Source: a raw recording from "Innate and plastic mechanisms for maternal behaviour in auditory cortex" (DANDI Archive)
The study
The authors imaged calcium in excitatory or inhibitory neurons of the auditory cortex of female mice while playing pure tones, recorded pup distress calls, or calls morphed in tempo. They compare mothers, pup-naive virgins and virgins co-housed with a mother and litter.

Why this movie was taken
It is one of many recordings in the collection, not chosen for what it shows. NV103 is a C57BL/6 pup-naive virgin, never co-housed, a control for hearing calls under the microscope on three consecutive days; this is day 3. Pure tones in half-octave steps were played, but sound times are not stored. One grey panel shows in vivo two-photon imaging of a calcium indicator (type not recorded) in excitatory neurons; a cell brightens as calcium rises with firing. The clip runs 0 to 58.11 s (228 frames, about 0.26 s apart), an excerpt of raw frames 334-567 of 1450. A 7-frame (1.8 s) running mean and 1.3 px smoothing blur brief events; fine flicker is photon noise. Contrast is fixed; motion and bleaching are uncorrected. Scale is not recorded, and the picture may be rotated or mirrored.

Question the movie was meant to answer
Do excitatory neurons in this naive control change brightness while tones are played, and if so, which ones and when?

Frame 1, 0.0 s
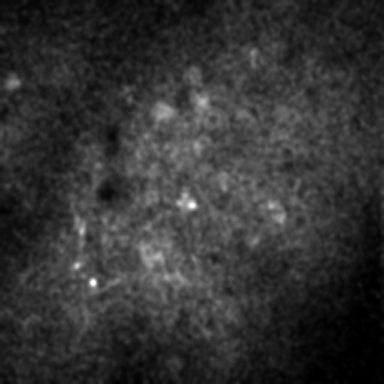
Excitatory (pyramidal) neurons of the auditory cortex sit here in a mesh of their own dendrites and axons, all filled with a calcium indicator. When tones drive the ear, activity relayed through the thalamus and neighbouring cortical cells depolarises these neurons. Each spike opens voltage-gated calcium channels, and the indicator brightens within a fraction of a second, then fades over roughly a second or more as calcium is pumped out. In other work, tone responses in the superficial cortex are sparse and unreliable, and neighbouring cells often prefer different frequencies, so the experiment asks which cells of this naive virgin respond, and when.

At this moment most of the population looks close to rest: somata barely stand out from the diffuse glow of the neuropil, and a few appear as faint rings around a dark centre, as expected if the indicator is kept out of the nucleus. A handful of cell bodies are brighter, and a tight central cluster and small spots beside thin processes are brightest. One frame cannot tell recent firing from high resting calcium, heavy expression or, for the compact spots, autofluorescent material. The dark gaps left of the labelled patch are probably blood vessels, which carry no indicator.

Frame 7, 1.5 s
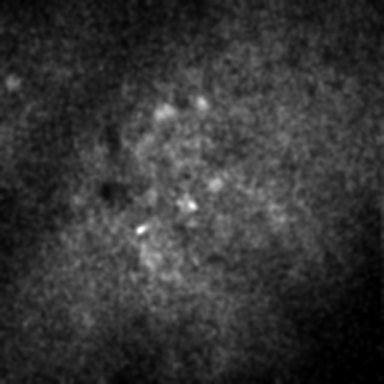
The tissue has probably shifted slightly in depth, as a brain does when the animal moves or breathes, so slightly different parts of these neurons now lie in the imaging plane. The thin processes and compact spots below and left of the centre fade together, while a short, oblique process below and left of the central cluster emerges as a faint line and becomes one of the brightest structures. Faint ring-shaped somata also disappear, and the upper vessel-like gap partly fills, which firing alone would not readily explain. The running mean would turn even an abrupt jump into this gradual cross-fade.

Calcium may still contribute: a soma just above and right of the central cluster brightens within the first half second, in step with the oblique process, and stays up. It is a candidate for a spiking neuron, though it too may have come into focus. The central cluster and the two bright upper somata persist, so their brightness looks like a sustained baseline rather than a brief response.

The diffuse neuropil, the mesh of dendrites and axons, also brightens by a few per cent and peaks near 1.0 s. That could be a weak shared calcium rise, whether driven by a tone, by movement or by internal state, or simply a brighter layer moving into the plane.

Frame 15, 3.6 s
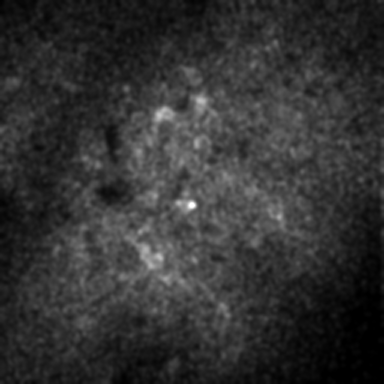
The imaging plane has probably shifted again, partly back toward its starting depth, so this interval shows mostly brain movement rather than firing. The short oblique process and the soma above and right of the central cluster both hold their brightness until about 1.8 s, then fade together and are nearly gone by 2.6 s. Their rise and fall are equally steep, as though both were in view for less than a second, whereas calcium normally leaves a cell more slowly than it enters. As they go, ring-shaped somata sharpen below the upper bright pair, the upper vessel-like gap darkens again, and a thin process, probably a dendrite or axon, emerges running obliquely below the centre. A fast calcium clearance could dim a cell, but it would not reopen a vessel gap or bring nuclei-excluding rings into view.

This weakens my earlier choice of that soma as a spiking candidate: it more likely passed through focus. The compact spot in the central cluster brightens and rounds while its surroundings dim, which also fits refocusing, though a local calcium rise is possible. The neuropil loses the few per cent it had gained, so its small rise ended with this excursion.

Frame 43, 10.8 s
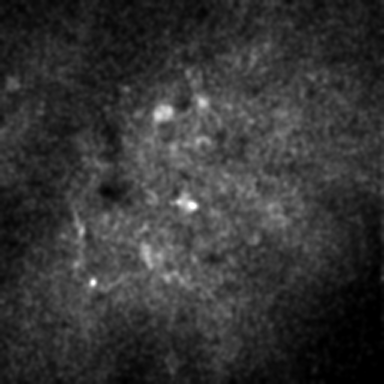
The left soma of the upper pair gives a short, step-like calcium-like rise late in this interval, on top of slower brain movement. Its brightness above its surroundings grows by about a third between 9.7 and 10.2 s and then stays level, which is how a brief burst of spikes would look after averaging over 1.8 s. The lower-left spot had been returning since 8 s and dips slightly as the soma starts to rise, so the two do not simply move together. A different slice through the cell remains possible, because nearby processes sharpen as well.

Most other changes fit depth movement. The lower-left compact spot and the thin, roughly vertical process beside it, probably a dendrite or axon, first return faintly around 4.5 to 5.5 s and weaken again by 6.4 s. They come back from about 8.2 s and are strong by 10.8 s. These are probably the structures lost in the first 1.5 s, and their joint, repeated comings and goings suit a plane drifting toward its starting depth. The oblique process below the centre loses contrast and the ring-shaped somata blur in between.

The central cluster stays bright throughout. The neuropil changes by only a couple of per cent, so no strong shared response appears.

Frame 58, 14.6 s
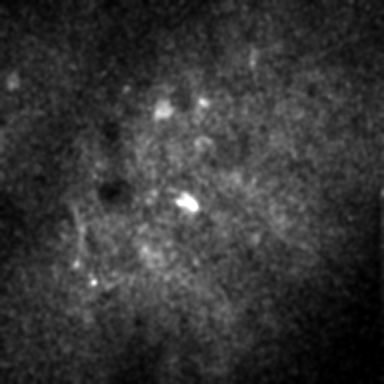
The central cluster is filling with signal steadily while the imaging plane makes another excursion, so calcium is probably rising in the cell or process there. It brightens from about 11.3 s and by 14.6 s stands about half as far again above its surroundings, becoming broader as well. The lower-left compact spot and the neighbouring vertical process meanwhile fade together, are lost by about 13 s and reappear by 14.6 s, as brain movement would make them do. The cluster does not follow that loss and return, although a changing slice could still contribute to its broader outline.

The left soma of the upper pair drops back from its raised level between 11.5 and 12.0 s, about half a second before the lower-left spot is lost, and starts to recover at 14.6 s. Its short plateau therefore looks more like a brief spike burst than part of the excursion. The ring-shaped soma below the pair blurs and sharpens again, which fits movement.

In the last half second the neuropil begins to brighten across much of the labelled patch, by about 4 per cent at 14.6 s, and a short process emerges at the upper right. A shared rise in activity may be starting.

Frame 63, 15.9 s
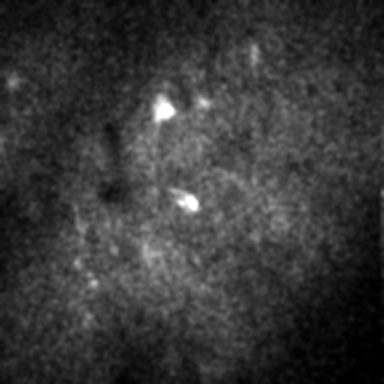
The tissue now shows its largest shared brightening so far, and the left soma of the upper pair rises with it, as expected if excitatory activity increases across the local network. The neuropil, which pools calcium in many dendrites and axons, climbs to about 9 per cent above its usual level by 15.9 s. The rise reaches much of the labelled patch, while the right partner of the bright pair hardly changes, so it is not a uniform change in illumination. A tone, a movement or a change in arousal could each drive it, and some of it could come from a shift in depth.

The left soma brightens from 14.3 s and then steeply between 15.6 and 15.9 s, ending at more than twice its 14 s contrast. It rises while the lower-left spot and vertical process fade, so it does not follow them. A burst of spikes loading the cell with calcium would do this, and the running mean would stretch an abrupt onset.

The plane is moving too: the ring-shaped soma is lost and the soma takes on a triangular, pyramidal outline with a thin process, probably its dendrite, below it. The central cluster peaks around 15.1 s, earlier than the left soma, and reveals a short process at its upper left, suggesting a cell body or dendrite rather than only a compact deposit.

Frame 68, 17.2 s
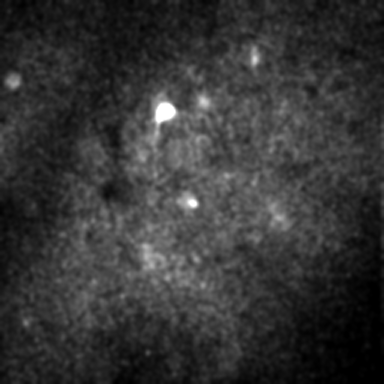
The left soma of the upper pair is filled with calcium, and its dendrite probably is too, so a strong burst of spikes remains the best reading. The soma stays saturated, and the process joined to its lower edge brightens steeply from 15.9 to 16.4 s and stays bright. A day earlier, in the same field of this mouse, the same cell repeatedly flared with an identical descending process, which supports a real calcium event in soma and dendrite. Saturation hides any further rise or early decay.

The imaging plane is also moving. The field shifts slightly sideways, the lower-left spot and vertical process fade out, and a round soma at the far left and the short process at the upper right become clearer. These opposite changes fit refocusing, although calcium could be rising in the last two.

The central cluster loses its upper-left process by about 16.4 s and shrinks to a compact core with a dimmer flank, falling by about a third. Calcium clearance after its peak near 15.1 s and a new slice could both cause this. The neuropil is dimming as well, from about 9 to 5 per cent above its usual level, so the shared rise is ending while the saturated soma outlasts it.

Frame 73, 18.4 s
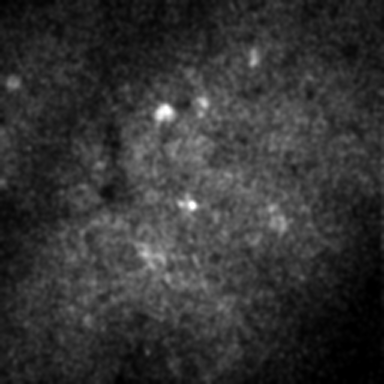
The left soma of the upper pair is losing its bright signal as the shared rise in the neuropil also ends, so calcium is probably being pumped out after a period of raised activity. It stays saturated until about 17.7 s, then its lower half dims first, leaving a brighter upper core by 18.4 s. The cell is still well above its level at 14 s, so calcium has not fully cleared. Its dendrite fades over the same second, nearest the cell first while a farther segment lingers, and the neuropil returns close to its usual level by about 18 s.

The plane is still moving, which may shape this decline. A dark gap opens beside the soma, the right partner gains a second lobe, and a ring-like soma to the right of the centre sharpens. The far-left soma dims by about a third and the upper-right process only slightly, so the plane does not simply return to its earlier depth. The uneven loss of the process could also come from a tilted dendrite being cut at a new level.

The central cluster separates into a bright core and smaller neighbours and stays dim compared with its peak near 15 s. No new shared rise appears.

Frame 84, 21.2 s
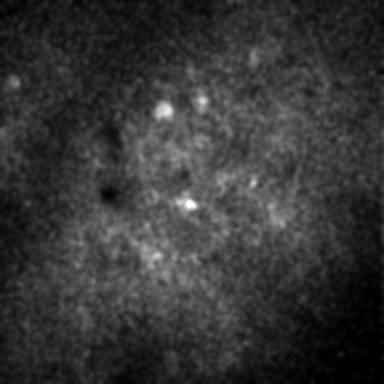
The left soma of the upper pair regains its calcium signal as the neuropil brightens a second time, so this cell is probably firing during another rise in local network activity. The soma refills by 18.9 s and stays saturated until about 20.2 s, while the neuropil climbs to about 5 per cent above its usual level near 19.7 s. The fall at 18.4 s was therefore only a brief dip. The upper-right process and the ring-like soma right of the centre change little during the refilling, which favours renewed spiking over refocusing, though a small tilt of the cell could contribute. The central cluster also brightens modestly from 18.9 s.

The soma declines from 20.2 to 21.2 s and the neuropil dips briefly near 20.7 s before starting up again. Calcium clearance suits this, but the upper-right process fades too, the left vessel-like gap darkens, and a small ring-shaped soma and a thin process at the right emerge, so the plane is probably moving again.

A compact spot right of and above the central cluster appears from 19.2 to 19.5 s, peaks around 20.2 to 20.7 s and weakens by 21.2 s. It may be a neurite with a local calcium transient, or one crossing focus. Nothing recorded here tells whether a tone set off the shared rise.

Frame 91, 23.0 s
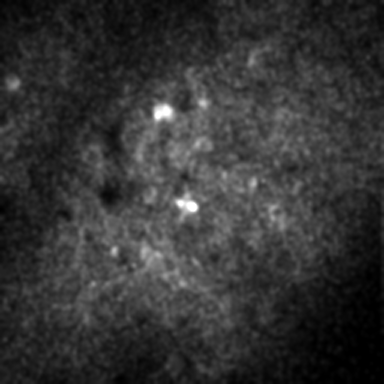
A third shared brightening passes through the tissue, and both the central cluster and the left upper soma rise with it, so several excitatory neurons are probably active together. The neuropil reaches about 9 per cent above its usual level near 22.0 s, then drops steeply by 23.0 s. The central cluster gains a left lobe and brightens by about a third between 21.2 and 21.8 s, reaching saturation. The left soma rebrightens from 21.5 s and adds a lower-left lobe, while its right partner shrinks to a small spot and does not join in. A tone, movement or arousal could be the trigger.

The plane is moving as well, so these rises are not pure calcium. A small spot below and left of the centre, nearer the cluster than the pair seen at the far lower left earlier, comes up gradually from 21.5 s and is brightest at 22.5 s. The thin process at the right is lost, fine oblique neurites sharpen below the centre and ring-like somata become clearer. The cluster's faster rise, completed before that spot peaks, still favours calcium entry in a cell there. By 23.0 s its lobes separate again and a short process extends below, which a changing slice could explain.

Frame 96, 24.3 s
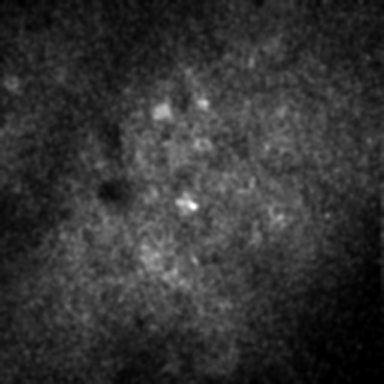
The left soma of the upper pair, the central cluster and the neuropil all lose signal together, so the run of shared activity is ending and calcium is being pumped out. The neuropil reaches its usual level by about 23.6 s. The soma falls steadily from a saturated, two-lobed profile to an even, much dimmer block by 24.3 s, close to its contrast at 14 s before the run began, a pace that fits clearance after firing. The cluster's left lobe dims from 23.3 s and its core shrinks, though it remains the brightest structure.

The imaging plane is probably also leaving the depth it had reached at 23.0 s. The small spot below and left of the centre fades from its 22.5 s peak and is nearly lost by 24.3 s, the upper-right process and far-left soma fade, and the oblique neurites below the centre blur. Meanwhile the right partner brightens slightly, and the soma below the pair becomes a clearer ring around its dark nucleus, so this is not a uniform loss of light.

Because so many structures dim at once, clearance and refocusing cannot be fully separated here. No new shared rise follows.

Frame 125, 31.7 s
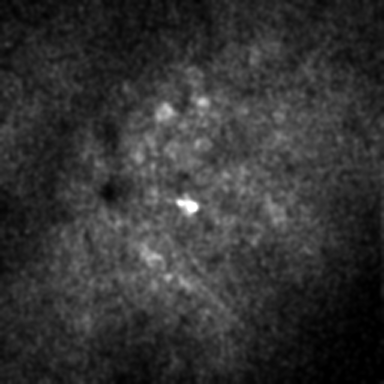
The central cluster now gives the strongest signal change of the interval, and its time course points to a burst of spikes in the cell there. It stays modest until 27.6 s, then jumps within about half a second as its lobes fuse into one broad saturated body. It holds for about 1.8 s, the length of the running mean, so the event beneath was abrupt in onset and faded within about a second, as a calcium transient does. A smaller renewed rise keeps it raised from about 30.5 to 31.7 s as it separates into two lobes. Saturation hides the true peaks.

The cell appears to fire alone. The neuropil stays within about 1 per cent of its usual level and the ring-shaped soma below the upper pair stays clear. A day earlier, in the same field of this mouse, the structure in this position flared as a single rounded soma, which supports a neuron here rather than a deposit.

Some depth movement continues: a thin neurite at the right appears by 26.4 s and fades after 28.2 s, before and after the jump rather than with it, and by 31.7 s a long oblique process, probably a dendrite or axon, emerges below the centre. The left soma of the upper pair brightens slightly around 27 s without saturating.

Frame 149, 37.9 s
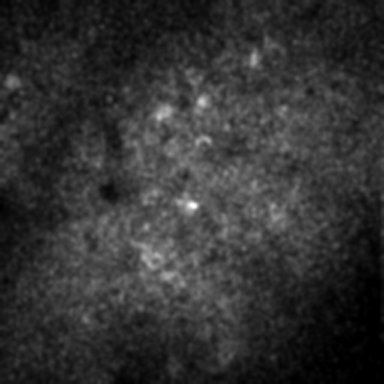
The central cluster finishes falling from its bright spell of about 28 to 32 s, probably through calcium clearance, while the imaging plane keeps moving. Its left lobe dims first, exposing a short leftward process at 32.8 to 33.8 s, and by 34.8 s only a compact core with a dim flank remains. Refocusing may contribute, because two lower-left spots appear during this fall and the long oblique process below the centre is lost.

From 34.8 to 37.9 s the core changes only modestly, even though the ring-shaped soma below the upper pair blurs and returns as a bright arc, one lower-left spot reappears and vanishes, and the far-left soma and upper-right process emerge. That relative steadiness favours a calcium contribution to the earlier peak, above a persistent baseline.

The left soma of the upper pair brightens slightly around 33 s, then dims, with no comparable burst. Below the centre, a soma resolves into a ring around its dark nucleus, as refocusing would produce. The neuropil stays within about 2 per cent of its usual level, so no shared response appears.

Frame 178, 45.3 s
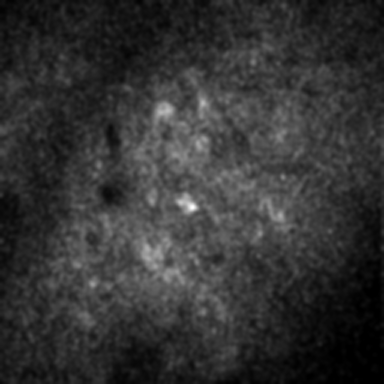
The excitatory neurons show no convincing new spiking here; slow brain movement probably carries the imaging plane through several of them. Below the upper pair, a soma goes from a bright arc to a fuller, dimmer profile by 40.4 s and a small ring by 45.3 s. The soma right of the centre turns from an oblong ring into a bent, process-like profile. Both fit different slices through cells whose nuclei exclude the indicator. The far-left soma and upper-right process fade, partly return by 42.8 s, then are largely lost together, as the long oblique process below the centre sharpens at 44.0 s.

The central cluster's core dims around 41.5 to 43 s, then recovers gradually as a broader, two-lobed body by 44.8 s. Modest calcium entry is possible, but a lower-left spot also returns by 45.3 s, and the slow recovery lacks the abrupt onset the cluster showed near 28 s. Focus therefore explains it as well.

The left upper soma stays moderate, and the neuropil stays within about 2 per cent of its usual level, so no shared response appears.

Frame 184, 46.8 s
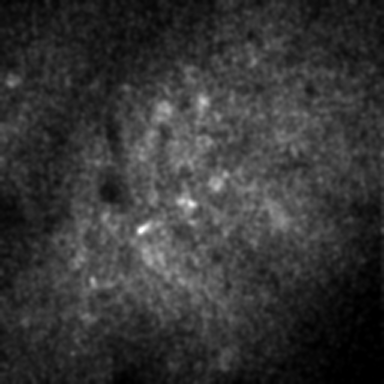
The imaging plane has probably jumped toward the depth it visited near 1 to 2 s, because the same two structures reappear together. The short oblique process below and left of the central cluster is faint at 46.3 s and among the brightest structures by 46.8 s. The soma above and right of the cluster rises in step with it, and the far-left soma, lost at 45.3 s, comes back.

The neuropil also brightens, by about 5 per cent at 46.8 s, as it did modestly near 1 s. A shared calcium rise that includes these cells could therefore look like this, and movement and network activity often go together. But the upper vessel-like gap partly fills again, the bent profile right of the centre blurs into a diffuse patch, and a short neurite appears beside the lower-left spot, none of which firing readily explains. This recurrence favours my view that the soma passed through focus at 1.5 s, although the rest of the tissue offers few landmarks to confirm that the depth is the same, and either structure may have high calcium of its own.

The central cluster shrinks and dims, probably from being cut at another level. The left upper soma stays moderate, with no new burst.

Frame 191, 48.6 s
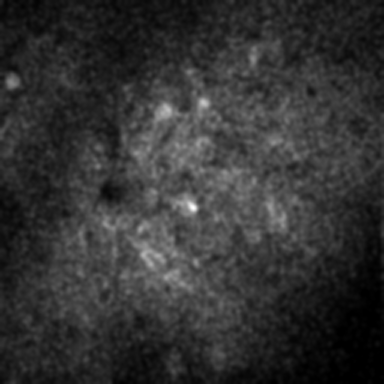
The imaging plane has probably left the depth it briefly revisited, so the main changes again come from brain movement rather than firing. The short oblique process and the soma above and right of the central cluster stay bright until about 47.9 s, then fade together and are nearly gone by 48.6 s, much as they did between 1.8 and 2.6 s. Their fall is as steep as their rise, as if both were in view for under a second, which suits a passing shift better than slow calcium clearance. The neuropil loses its roughly 5 per cent gain over the same second. Meanwhile a ring-shaped soma sharpens below the centre, the bent profile right of the centre returns and a faint vertical neurite appears at the lower left, which clearance would not cause.

The far-left soma behaves differently. It returned with those two structures but grows brighter and more distinct as they vanish. Calcium may be rising there, though a cell extending deeper or shallower would also stay in focus longer, and it has sharpened and blurred with depth before. The central cluster contracts to a bright core at its right end, probably from a new slice.

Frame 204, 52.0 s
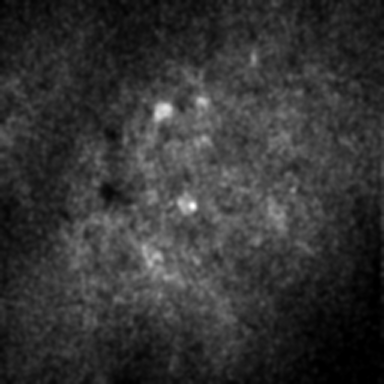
The left soma of the upper pair is again the best candidate for a firing neuron. It stays moderate and changes outline until 51.5 s, then brightens steeply, gaining more than a third by 52.0 s, while its right partner holds or dims slightly. Calcium entry during a burst of spikes would suit this rise. The plane is still moving, however: the profile right of the centre, which had become a small ring around 50.2 to 50.9 s, blurs over the same half second.

The central cluster peaks earlier. A left lobe joins its core from 49.7 s, both are bright from about 50.2 to 51.2 s, and by 52.0 s the lobe has become a dim flank. After averaging, a brief calcium transient would look like this, but this two-lobed shape has also come and gone with focus before.

The far-left soma peaks at 49.7 s, fades after 50.2 s and is lost by 52.0 s, through calcium clearance or refocusing. These cells peak at different times and the neuropil stays within about 2 per cent of its usual level, so no clear shared response appears.

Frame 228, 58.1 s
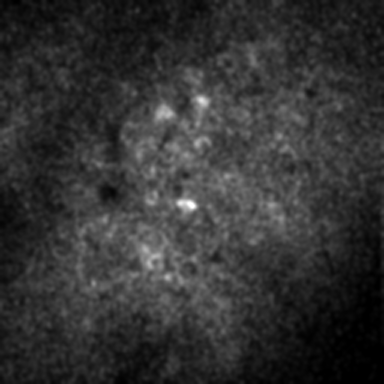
The left soma of the upper pair peaks at about 53.0 s, then falls to a moderate level by 55.0 s and stays there, as expected if a spike burst loaded it with calcium that was then cleared. The underlying event rises sharply and fades over about a second. Two lower-left spots appear near the peak, so refocusing may contribute. Yet the brighter spot is strongest only at 53.8 s, when the soma already dims, and it returns at 57.1 s without the soma, which favours calcium. The neuropil brightens by about 3 per cent near the soma's peak, a weak shared rise at most.

The plane still moves: the soma below the pair sharpens into a ring from 55.0 s, the right partner brightens, and the profile right of the centre bends, rounds and blurs. The central cluster regains its left lobe by 54.0 s and is brighter and more compact by 58.1 s. Calcium may be rising there, but nearby rings sharpen too, and the clip ends before any decay.

Across the clip, the left upper soma is the best candidate for firing, with the central cluster next. The strongest shared brightening came in three waves between about 14.5 and 23 s, but without sound times none of these changes can be tied to a tone.

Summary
Excitatory neurons of the auditory cortex turn sound-driven input into spikes. Each spike admits calcium, and the indicator brightens, then fades as calcium is pumped out. Over 58 s most somata stayed near their resting brightness, but the neuropil, the mesh of their dendrites and axons, brightened across much of the labelled patch in three waves: by about 9 per cent at 15.9 s, 5 per cent at 19.7 s and 9 per cent at 22.0 s. Smaller rises came near 1.0, 46.8 and 53 s.

The left soma of the upper pair rose with the three waves. It rose steeply at 15.6 to 15.9 s together with a dendrite-like process, dipped at 18.4 s, refilled by 18.9 s, declined after 20.2 s and rebrightened by 22 to 23 s. It also rose briefly at 10.0 s and again at 52.0 to 53.0 s. The central cluster grew from 11.3 to 15.1 s, joined the third wave, and jumped alone at about 27.9 s.

The tissue also moved: thin processes, compact spots and nucleus-excluding rings repeatedly came and went. A short oblique process and a soma emerged together near 1.5 and 46.8 s for about a second. The far-left soma, clear at 0.0, 14.6 and 23.0 s, was lost by 45.3 s and back from 46.8 to 50 s.

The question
The movie answers only partly. Yes, a few excitatory neurons change brightness. The left upper soma is the best candidate for firing, at 10.0, 15.9, 18.9 and 52.0 to 53.0 s. The central cluster is the next, above all at 27.9 s, when it rose abruptly and faded while the neuropil stayed flat. A day earlier, in the same field of this mouse during morphed calls, matching structures in the same positions flared strongly, the first with an identical process and the second as one rounded soma, so both are probably neurons. Depth shifts of a few micrometres strongly affect small structures but change somata relatively little [PMC7318612], so the flicker of spots and thin processes fits movement better. The shared waves may be network activity, but sideways shifts near 16 s mean that movement may add to them. Without sound times, no rise can be assigned to a tone. Sparse, brief or subthreshold responses could be hidden by averaging, noise and saturation.

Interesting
1. Three waves in the neuropil between 14.5 and 23 s coincide with the left soma's brightest spell. In mouse visual cortex, neuropil signals fluctuate coherently without any stimulus [PMC5519560], and in auditory cortex some neurons change activity with small whisking movements, which tones themselves can trigger [PMC13326863]. These waves could be tone responses, arousal or movement. Confidence that they occurred is high; in any cause, low. Sound times with video of face and body would separate these.

2. The oblique process and neighbouring soma appear together twice, each time for under a second with an equally steep rise and fall. A brief depth shift is the likeliest cause, but the rest of the tissue does not clearly match between the two visits, so my confidence is moderate. Fast volumetric imaging with a calcium-insensitive second fluorophore would test it.

3. The left soma and central cluster sometimes rise together, near 22 s, and sometimes alone, at 27.9 and 52 s. They could share some input yet prefer different sounds. Confidence is low. Repeated tones of known frequency, aligned to each cell, would show whether their tuning differs.

